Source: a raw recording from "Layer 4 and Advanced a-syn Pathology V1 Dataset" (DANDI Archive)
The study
Mice were injected in primary visual cortex (V1) with alpha-synuclein preformed fibrils, which seed Lewy-like aggregates, and neuronal calcium was imaged there in vivo. The Scnn1a-Cre:GCaMP8s mice, imaged 3-6 months after injection, cover layer 4; a separate Thy1-jRGECO1a group covers advanced pathology.

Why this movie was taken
It is one of many runs collected to follow V1 activity over time after injection. It is a spontaneous activity run (spont01) in live mouse 1778, 5 months after injection; the file does not say whether this mouse received fibrils or was a control. Two-photon imaging at 10 Hz of GCaMP8s, targeted mainly to layer 4 excitatory neurons; it brightens when they fire and does not label aggregates. Left: fluorescence, fixed contrast. Right: dF/F in the same field against each pixel's 30th percentile in this clip, black 0% to white +142%; fine speckle is noise, embossed edges are tissue motion. The clip is raw frames 480-1079 of 3000, 4 averaged per frame (150 frames, about 0.4 s apart, 0 to 59.6 s), rigidly aligned and smoothed, so brief events are blurred in time. Depth and scale are not recorded; no stimulus is recorded.

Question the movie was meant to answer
What spontaneous calcium activity do the labelled V1 neurons show, in which cells and when, and how is it related between cells?

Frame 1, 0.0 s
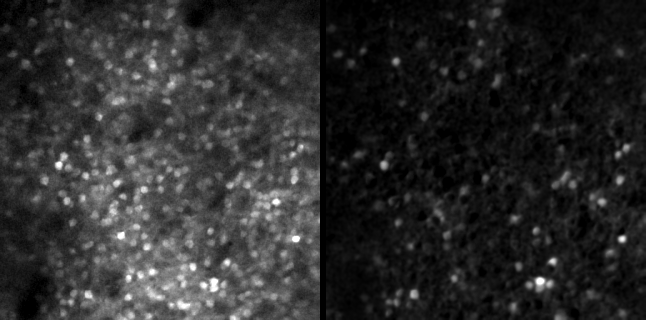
The labelled cells are mainly excitatory layer 4 neurons of mouse V1, the main cortical recipients of thalamic visual input, which excite one another locally and drive the layers above. When such a neuron spikes, voltage-gated channels admit calcium, GCaMP8s binds it and brightens, and the signal fades as calcium is pumped out and buffered. Hundreds of small, rounded somata sit in a hazy neuropil of labelled dendrites and axons; the dark gaps at the edges are probably blood vessels, which lack the indicator. With no stimulus recorded, the run asks what this network does on its own, where firing depends on recurrent input, thalamic drive and arousal. In fibril-injected mice, aggregates could disturb that balance, but this animal's treatment is unknown.

At the start the population is sparsely active. Several dozen scattered somata stand above their own baselines in dF/F while most remain near theirs, so bright resting fluorescence alone is no guide to firing. The strongest response belongs to a neuron in a tight group low in the field, whose immediate neighbours are also raised. They may share input, although out-of-focus light could spread between touching cells. One frame cannot show whether these signals are rising or decaying.

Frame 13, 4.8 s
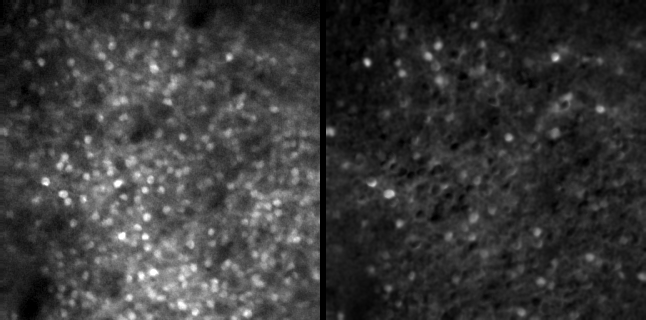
The active set of neurons turns over within five seconds, as different cells take brief turns firing rather than the whole population firing together. An upper-left neuron lights up at 0.8 s and one near the top at 1.6 s, then both dim. In the tight group low in the field, the main neuron stays at the display's upper limit until 2.8 s and then fades slowly, keeping about half its signal at 4.8 s, while its weaker neighbours fade sooner. GCaMP8s signals halve in about 0.2 s in fly neurons (PMC10060165), so this persistence probably reflects repeated firing. The unequal fading argues that light spread alone does not explain the neighbours.

Elsewhere, a neuron near the centre jumps from baseline at 2.8 s, peaks at 3.2 s and is still well raised at 4.8 s, so it too has probably kept spiking. By 4.8 s two neighbouring neurons on the left are prominent.

The haze between somata also climbs, most clearly in an upper patch at 4.0 s, until the field is nearly 30% above baseline at 4.8 s. Silent somata brighten less than the tissue around them, which fits synaptic and dendritic activity in the neuropil. The embossed cell edges at 4.0-4.8 s show sideways tissue motion, but that moves light between neighbouring points and cannot itself brighten the whole field.

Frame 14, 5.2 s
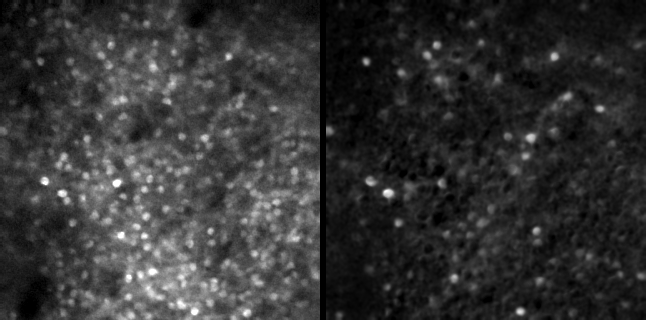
A small set of neighbouring neurons right of centre has just fired. One soma only slightly raised at 4.8 s is now among the strongest responders, and the cell just below it is also up, with a weaker third beyond. Going from near baseline to a strong response within one 0.4 s step fits a short burst of spikes opening calcium channels. These somata are separate, so spread of light is a less likely explanation than shared or recurrent input, though one co-rise could be chance. The soma immediately to the left is instead fading, so proximity alone does not set the timing.

In the neighbouring pair on the left, the lower neuron brightens further and the upper one stays up, probably through continued firing. A neuron at the lower edge, climbing since about 4.0 s, also becomes strong.

Meanwhile the haze between somata falls slightly although the tissue is no better aligned than at 4.8 s, so this small drop probably reflects subsiding neuropil activity. The somatic rises run against it. The crescent-shaped signal on a bright cell left of centre may be motion rather than firing.

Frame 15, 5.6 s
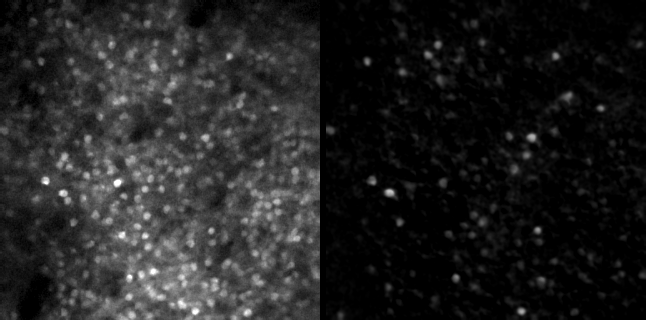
The network is quieting: the neurons that fired at 5.2 s are mostly clearing calcium, and no comparably strong new responder joins them. In the group right of centre, the strongest soma dims moderately and the cell below it more clearly. The weaker third falls only about as much as its surroundings, so it may still be firing. These unequal declines suggest that the cells share some input but keep their own spike timing. In the left pair, both dim, but the lower neuron remains the strongest responder, probably through continued spiking.

The haze between somata drops from more than 20% above baseline to near baseline across almost the whole field within one 0.4 s step. A field-wide fall in dendritic and axonal activity is the likeliest reason, for example as arousal-linked drive ends. The tissue does not settle back in this step but shifts slightly further, and a sideways shift could not darken the whole field; a small focus change cannot be excluded. Because the fading haze also adds less light at the somata, the small dips in individual cells are not firm evidence of reduced firing.

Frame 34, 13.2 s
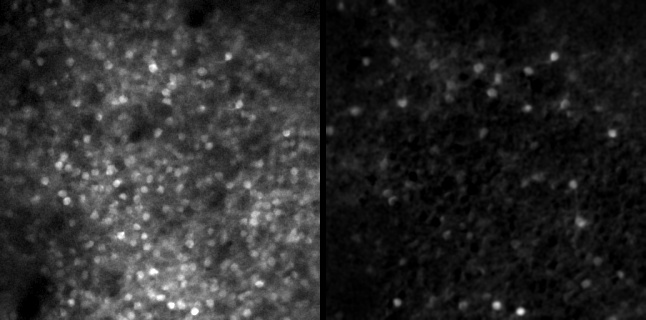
The network goes through a lull and then becomes active again with a largely different set of neurons. The group right of centre clears its calcium to near baseline by 8.0 s, and the left pair is faint by 9.6 s, when only a few somata remain clearly raised. One neuron at the lower edge stays above baseline in every frame, dipping at 8.0 s, so it is probably firing repeatedly through the lull.

By 10.8 s the tissue moves strongly, blurring the somata, while a few neurons brighten. The haze jumps with that blur and falls back as the cells sharpen at 11.2 s, so motion or a focus shift probably produced much of it. Activity then builds unevenly: a second neuron at the lower edge and one on the right are up by 12.0 s, and a scattered upper group and one near the right edge by 13.2 s. The haze rebuilds alongside them with the somata sharp, so this slower rise is more likely to be real neuropil activity. The mouse probably moved, and arousal-linked input may have helped recruit these cells, but behaviour is not recorded.

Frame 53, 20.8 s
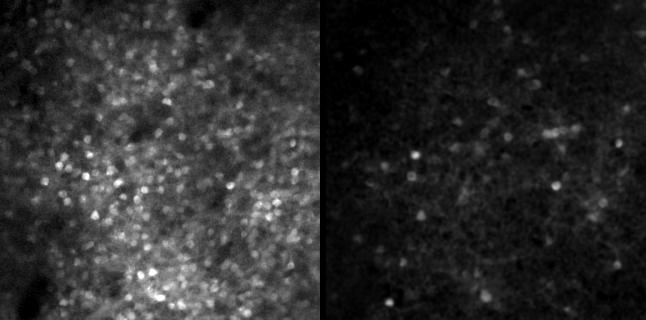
The network passes through a second lull, and different neurons then start the next active period. An upper neuron reaches the display's upper limit at 13.6 s and is still very bright at 14.4 s, when the haze has collapsed; many other somata also stay sharply raised, so those responses do not depend on the haze. By 16.0-16.8 s nearly all labelled cells are close to baseline. The faint streaks at 15.6 s are mostly tissue motion.

Activity returns at 17.6 s, when the haze briefly rises across the field with little edge embossing while several scattered neurons come up, including one near the lower edge that peaks at 18.4 s and then decays. This pairing suggests shared synaptic drive to the neuropil and to a few cells that reach threshold. A triangular soma on the left rises to a peak at 19.6 s, joined by a pair above centre. By 20.8 s those cells have mostly dimmed, and others are up on the left, right of centre and at the lower left. A row of touching somata also brightens, perhaps through shared input, though light spread could contribute.

The haze rises again at 20.8 s, with the cells unusually sharp and well aligned, so dendritic and axonal activity is more likely than motion.

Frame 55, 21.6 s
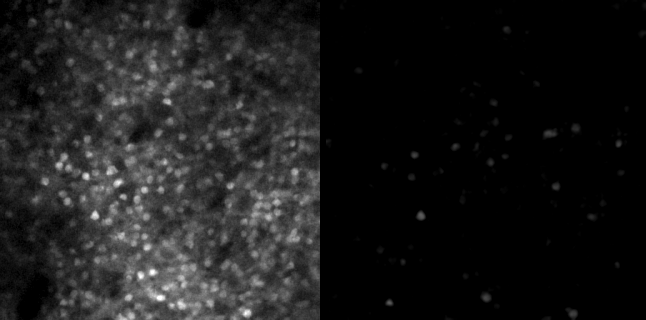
The brief rise in the haze between somata ends, but individual neurons keep their own timing. The triangular soma on the left, which had dimmed at 20.8 s, brightens again at 21.2 s and is the strongest responder at 21.6 s. It has probably fired again. A neuron near the centre and one at the lower right edge rise modestly as the haze falls, so a field-wide change cannot explain them. In contrast, the strong cells on the left, right of centre and at the lower left all fade, as expected if spiking slows and calcium is cleared.

In the row of touching somata, the far-right cell drops at 21.2 s and then holds while its brightest neighbour keeps fading, so light spread alone is unlikely to explain its signal.

The background drops below its reference level, as it did in the lulls near 8.0, 9.6 and 16.0 s. That reference is a low level over the clip rather than true silence, so this probably marks the quietest neuropil activity. Silent somata darken less than the tissue around them, which a simple loss of light would not do. Less neuropil light still reaches the somata, which slightly exaggerates their declines.

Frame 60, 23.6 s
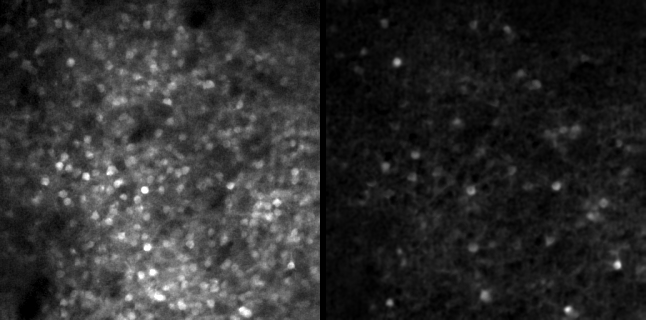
The network moves from scattered single-cell firing into another rise shared by cells and neuropil. In the quiet background, an upper-left neuron goes from baseline to the strongest response by 22.0 s and then declines slowly until 23.2 s. This fits a burst of spikes, with later spikes probably slowing the decay. The triangular soma on the left fades over the same period.

On the right, a neighbouring pair builds gradually from 22.4 s, before the haze returns, so local or shared input is probably recruiting those cells. A lower-right neuron, weakly raised for about 2 s, brightens at 23.2 s and sharply at 23.6 s, probably as its firing intensifies, and one near the lower right edge follows the same course. A neuron near the centre jumps from near baseline in the last step.

The haze begins to return at 23.2 s in the lower-right part of the field, where these cells are, and spreads field-wide at 23.6 s, while many somata remain dark gaps within it. The cells stay sharp and well aligned, so dendritic and axonal activity is more likely than a light change or motion, though it could inflate the smaller somatic rises.

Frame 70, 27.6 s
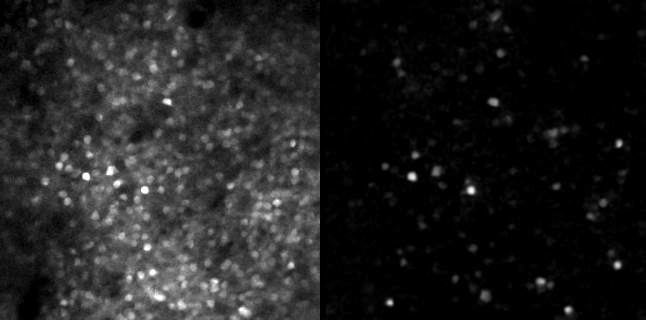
The network now builds a staggered burst of activity on the left, with neighbouring neurons firing in turn. The leftmost brightens at 24.8 s, a second becomes very strong by 25.6 s, and a cell just above the second joins by 26.4 s, with a weaker rise to its right. Excitation passing between these cells could produce this order, but so could common input reaching neurons with different thresholds. The upper cell then fades fastest, so the cells keep separate firing patterns.

A central neuron, already strong at 24.0 s, intensifies to the display's upper limit by 26.4 s, and the main neuron of the tight group low in the field becomes strong again by then. The lower-right neuron stays raised throughout, and the upper-left one until about 26 s, far longer than one spike's calcium signal would last, so both have probably fired repeatedly.

The haze is near baseline at 24.0-24.4 s, returns at 25.2 s and is gone again at 27.6 s. The strongest somata outlast it. A neuron near the right edge jumps at 27.2 s and stays bright as the haze disappears. Embossed texture at 25.2 s and again at 26.4-26.8 s marks tissue motion, so movement-linked drive is possible but unproven.

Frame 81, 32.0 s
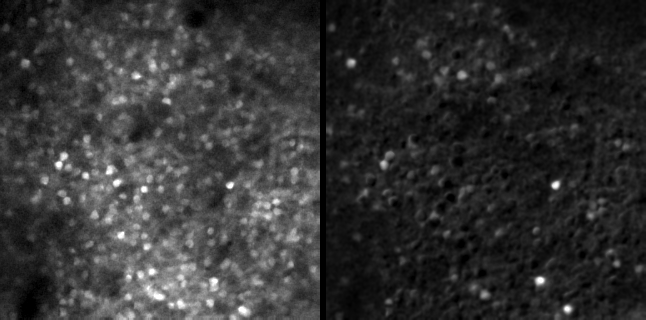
The left-sided burst dies away, and activity passes to widely separated neurons rather than spreading through the same group. The strongest left neuron loses much of its signal by 29.2 s, while the central one takes until about 31 s. That slow fade probably means further spikes kept admitting calcium as the cell cleared it.

An upper neuron, faintly up at 28.4 s, peaks at 29.2 s, when one at the upper left also jumps from near baseline. The first then declines, but the second dips by 30.4 s and rises again from 31.2 s, so it has probably fired a second time. Low in the field, the main neuron of the tight group recovers from a dip and is very bright by 30.4 s; one right of centre builds more slowly to its peak at 32.0 s. Their distance apart favours common input or coincidence over light spread. A left pair starts to rise at 31.2-31.6 s, while the tissue is still steady, so this rise probably includes real firing.

The haze climbs sharply at 32.0 s with heavy edge embossing. A sideways shift explains the embossing but not a rise of about a fifth across the whole field, so the mouse may have moved as neuropil activity increased; a focus shift could add to it.

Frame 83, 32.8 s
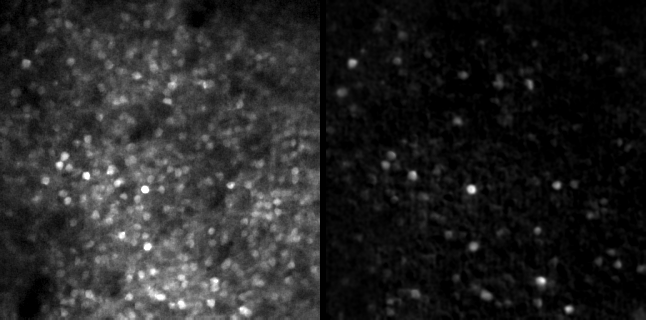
Firing passes to another scattered set of neurons while the shared haze subsides. A neuron near the centre, only modestly raised at 32.0 s, climbs at 32.4 s and is the strongest responder by 32.8 s. That two-step climb probably means further spikes added calcium, although averaging could smear one quick burst across two frames. A left-of-centre neuron, one below the centre and a few weaker cells near the top and upper left also emerge. They rise against a falling background, so the haze cannot have produced their signals. Their separation points to common input or coincidence rather than light spread.

The neuron right of centre steadily clears calcium after its peak, while its weaker right-hand neighbour dims much less, so the two keep separate timing. The strong cells low in the field also decline.

The haze and embossed edges fade together. That is what movement-linked neuropil drive would produce, but it would also follow from a focus shift during motion, so the two cannot be separated here. The left pair dims less than its surroundings.

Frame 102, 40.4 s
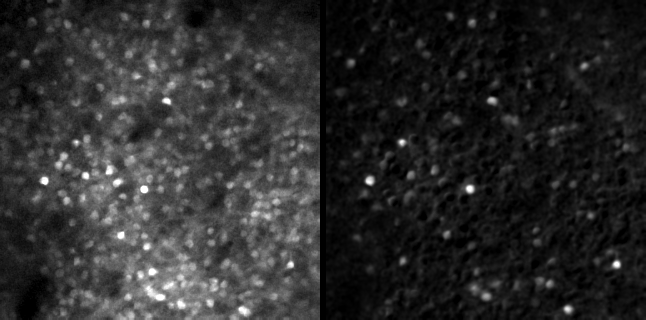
The network reaches a burst shared by scattered neurons, quiets for several seconds, then begins another active period that includes one of the same cells. At 33.2 s neurons left of centre and below the centre jump to the display's upper limit in one step, joining the already bright central one, while others elsewhere in the field rise with them. At 34.0 s they are still strong against a dark background, so this co-firing does not depend on haze, and its spread across the field favours common drive. They dim by 35.2 s and most are faint by 38.0 s, as calcium is cleared faster than new spikes admit it.

Neighbours keep separate timing. In the pair right of centre, the right cell becomes the brighter by 36.4 s. In a lower-right pair, the left cell leads at 36.8 s, but the right one rises at 38.0 s and is very strong by 38.4 s. Common drive therefore probably biases firing without fixing each cell's spikes.

An upper neuron and a left one also rise by 39.2 s, before embossed edges appear at 39.6 s, so motion did not create those signals. The central neuron returns from a faint level to very bright in that 39.6 s step, implying a second burst; movement-linked drive is possible but unproven.

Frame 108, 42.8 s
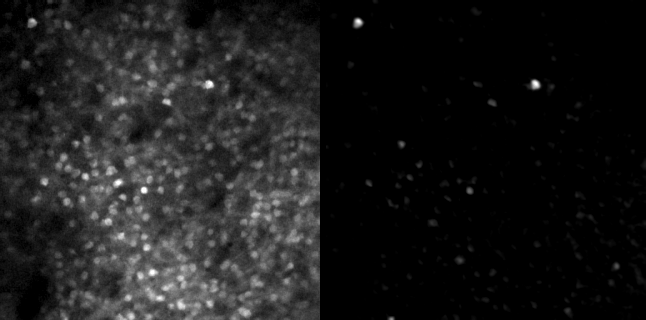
The active period breaks up: most neurons that were firing at 40.4 s clear their calcium, while two distant ones build up. The left neuron loses most of its signal by 41.2 s, but the central one stays strong until about then and fades to weak by 42.8 s. The central cell probably kept spiking for longer.

A soma above and left of centre peaks briefly near 41.2 s. A neuron right of centre in the upper field emerges in that frame and strengthens through 42.4 s, while one in the upper-left corner climbs to bright by 42.0 s; both remain strong at 42.8 s. Climbs over about a second fit repeated spiking. Their separation suggests common input or coincidence.

A diffuse, elongated patch beside an upper soma outlasts the embossed edges, so it may be an active dendrite or an out-of-focus cell rather than motion.

The haze falls below baseline by 42.8 s, probably exaggerating the fading of weaker cells but not creating the two late responses.

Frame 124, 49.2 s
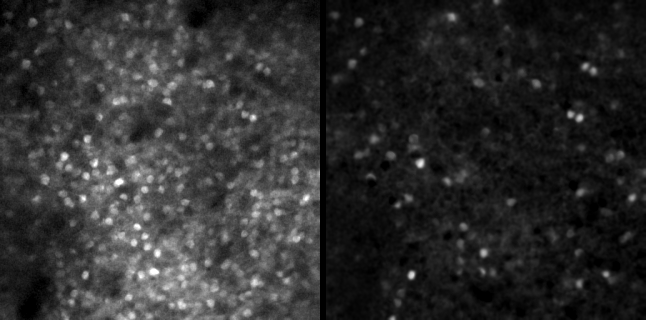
The network enters a longer active period in which neurons join at different times and often stay raised for seconds. At 44.8 s several separated neurons around and below the centre switch on together as the haze rises slightly, which fits shared drive. The upper neuron right of centre remains very bright until then and later declines with a partial recovery at 46.4 s, while the upper-left one fades more gradually.

In a close pair at the upper right, the left cell leads at 44.0-44.8 s, but the right one joins by 46.0 s and is far stronger by 47.2 s. Local excitation could produce that order, as could shared input with different spike timing. A right-edge neuron peaks near 45.6 s, fades and fires again at 47.2 s, when one to its left also jumps; the latter fades first. A left-of-centre soma peaks at 47.6 s and again at 48.8 s, and a lower-left neuron, bright from 45.2 s, peaks at 45.6 and 48.8 s, so both fire repeatedly.

These responses persist when the haze drops at 46.0 and 48.0 s. It returns at 49.2 s with the tissue steady and many silent somata darker than their surroundings, which makes neuropil activity the likely source rather than motion.

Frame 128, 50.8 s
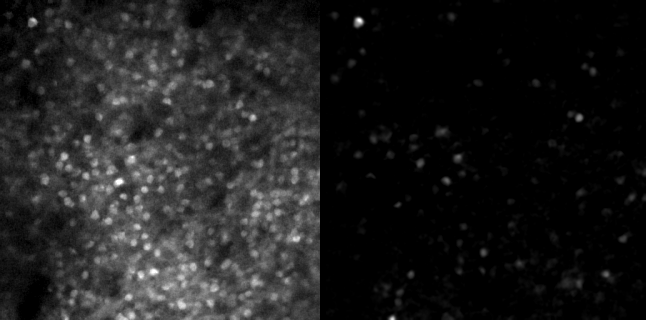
The shared active period winds down as most neurons clear their calcium, but a few cells fire against the trend. The left-of-centre soma and the bright lower-left neuron, both at a peak at 48.8 s, fade steadily from 49.2 s, with no sign of renewed spiking. In the close pair at the upper right, the left cell dims more than the right, so their spike timing stays separate.

A soma near the centre strengthens at 49.6 s and then nearly holds its level as its surroundings darken. The upper-left neuron, only moderately raised until 50.4 s, becomes the strongest responder in one step at 50.8 s, as expected for a burst of spikes. The falling haze cannot explain either rise.

The haze declines over about 1.6 s to near its reference level while the tissue stays steady. Waning dendritic and axonal activity is the simplest reading, and it fits the fall in the number of active cells over the same time. The lost neuropil light slightly exaggerates the somatic fading.

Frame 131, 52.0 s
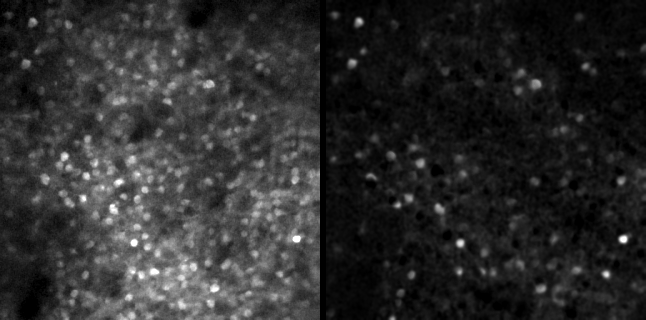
The network starts another active period straight after the lull, recruiting mostly new neurons before the haze returns in full. The lower-right neuron brightens by 51.2 s and is among the strongest responders by 51.6 s. A lower-central neuron and another farther down, which also emerge at 51.2 s, strengthen by 51.6 s while their surroundings darken, so the haze cannot explain their rise. Repeated spikes probably build these signals, and the cells' separation favours shared input or coincidence over light spread.

A left-of-centre soma builds through 52.0 s, when an upper cluster and a second upper-left neuron rise abruptly. Haze could inflate these later responses, but they far exceed their surroundings. Conversely, the right cell of the upper-right pair is dimmer at 52.0 s than at 50.8 s despite that rising background, and the soma near the centre no longer climbs, so both are probably clearing calcium.

Silent somata stay dark within the returning haze and edge embossing is slight, which fits neuropil activity better than motion.

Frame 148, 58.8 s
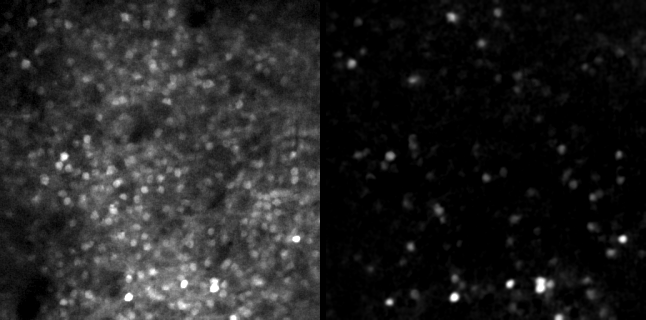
Activity now concentrates in a group of neurons low in the field, which join in turn and keep firing while most of the network quiets. Two separated neurons there, near or only modestly above baseline at 53.2 s, rise at 53.6 s and are very strong by 54.0 s; both stay so through 58.8 s. GCaMP8s signals from a single brief burst should fade sooner, so repeated spiking probably sustains them, although the display's upper limit may hide rises and dips. The soma touching one of them, the main neuron of the earlier tight group, climbs to strong by 56.4 s, and another to its left by 57.6 s. Local excitation could produce this order, as could common input. Light spread may add to the touching pair, but not to the separate cells.

The first two cells light up as haze and some edge embossing also rise, peaking at 54.0 s, when other scattered neurons come on too. They stay at full brightness when the haze collapses at 54.4 and 56.0 s, so neither haze nor motion created their signals; a shared drive may have reached cells and neuropil together. Elsewhere, the upper-left neuron and a central one that peaks at 54.0 s clear their calcium, while the lower-right neuron stays bright and dims only late. By 58.8 s an upper neuron has strengthened, so firing is not confined to the low group.

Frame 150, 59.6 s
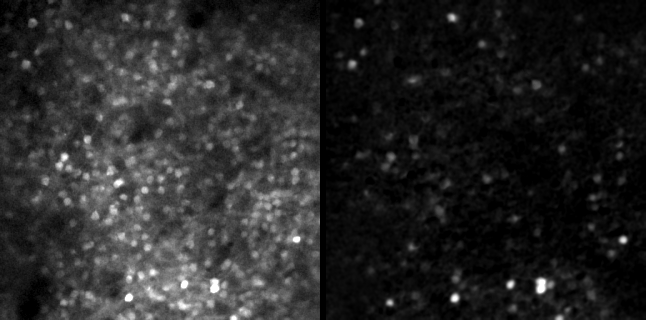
The low group of neurons keeps firing to the end of the clip while most other active cells clear their calcium. The touching pair there stays at the display's upper limit, so spiking probably continues to replace the calcium being cleared. The two separate neurons to its left both dim by 59.6 s, so the group is not locked to one time course. The left-of-centre neuron, a second upper one and several right-hand cells also fade, even as the haze faintly rises at 59.6 s, which makes real calcium decay the likely cause.

Two distant neurons go against this trend. An upper one right of centre emerges at 59.2 s, before most of the haze, and strengthens, while one in the upper-left corner climbs over the same two frames to well above its surroundings.

The weak haze is probably early neuropil activity, though a slight focus shift is possible; the clip ends before showing which. Over the minute, neurons took staggered turns within shared active periods, which fits common drive with individual spike timing.

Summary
Layer 4 excitatory neurons in V1 combine thalamic input with excitation from one another. Spiking admits calcium, GCaMP8s brightens, and the signal fades as the cell clears it. With no recorded stimulus, this network stayed sparsely active: from almost none to about 40 scattered neurons stood clearly above their surroundings, and the set kept changing. Firing waned by 8.0-9.6 s, resumed unevenly from about 10.8 s, and nearly stopped at 16.0-16.8 s. Further active periods followed, including a staggered left-sided burst at 24.8-27.6 s, a one-step co-firing of scattered cells at 33.2 s and a longer sequence at 44-49 s. After a brief lull at 50.8 s, neurons low in the field joined in turn from about 54 s, and a touching pair there stayed very bright to 59.6 s. Large responses typically took 1-2 s to halve, probably through repeated spiking. The haze between somata rose and fell with the number of active cells, often with the tissue steady (17.6, 20.8, 23.6 and 49.2 s), so it is probably mostly neuropil activity, for which jGCaMP8 sensors give strong signals (PMC10060165). Motion or focus added to it at times, most clearly at 10.8 s.

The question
The movie answers this in good part. Scattered neurons fire in brief or sustained episodes: the active sets differ at 0.0, 13.2, 32.0 and 49.2 s, although some cells return. Activity is shared: the number of active cells swings about twice as widely as it would if each neuron kept its own pattern but at an unrelated time. Yet single pairs are only weakly correlated (about 0.03-0.05 on average), and beyond touching cells this does not fall with distance, so a weak field-wide drive fits better than local clusters. Neighbours often joined or faded separately (24.8-27.6, 44.0-47.2 and 54.0-59.6 s), so that drive does not fix each cell's timing. One minute is short, averaging hides fast order, and a cell active through most of the clip would look like baseline. Pathology effects cannot be judged; in another cortical area, fibril-seeded mice showed more spontaneous activity and synchrony (PMC8643497), but this animal's treatment is unknown.

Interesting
First, one neuron in the tight group low in the field is strong at 0.0-3 s, about 26-33 s and 56-59.6 s. The soma touching it was moderately raised at the start, nearly quiet at 32.0 s and at the display's limit from 54 s. So a highly excitable cell recurs with changing partners, rather than a fixed ensemble. Traces from all 3000 frames, compared with time-shifted data, would test this.

Second, in the close upper-right pair the left cell led at 44.0-44.8 s and the right became stronger by 47.2 s. Local excitation or shared input with different thresholds could explain it. The order is clear, but one episode cannot show cause. Repeated events, or stimulating one cell optogenetically while imaging the other, would help.

Third, activity tended to be higher when the tissue moved, yet haze and cells also rose with no motion (20.8, 23.6 s) or just before it (39.2 s). Arousal may recruit neurons before or during movement. I am unsure; pupil and running records plus an activity-independent fluorophore could separate drive from motion.

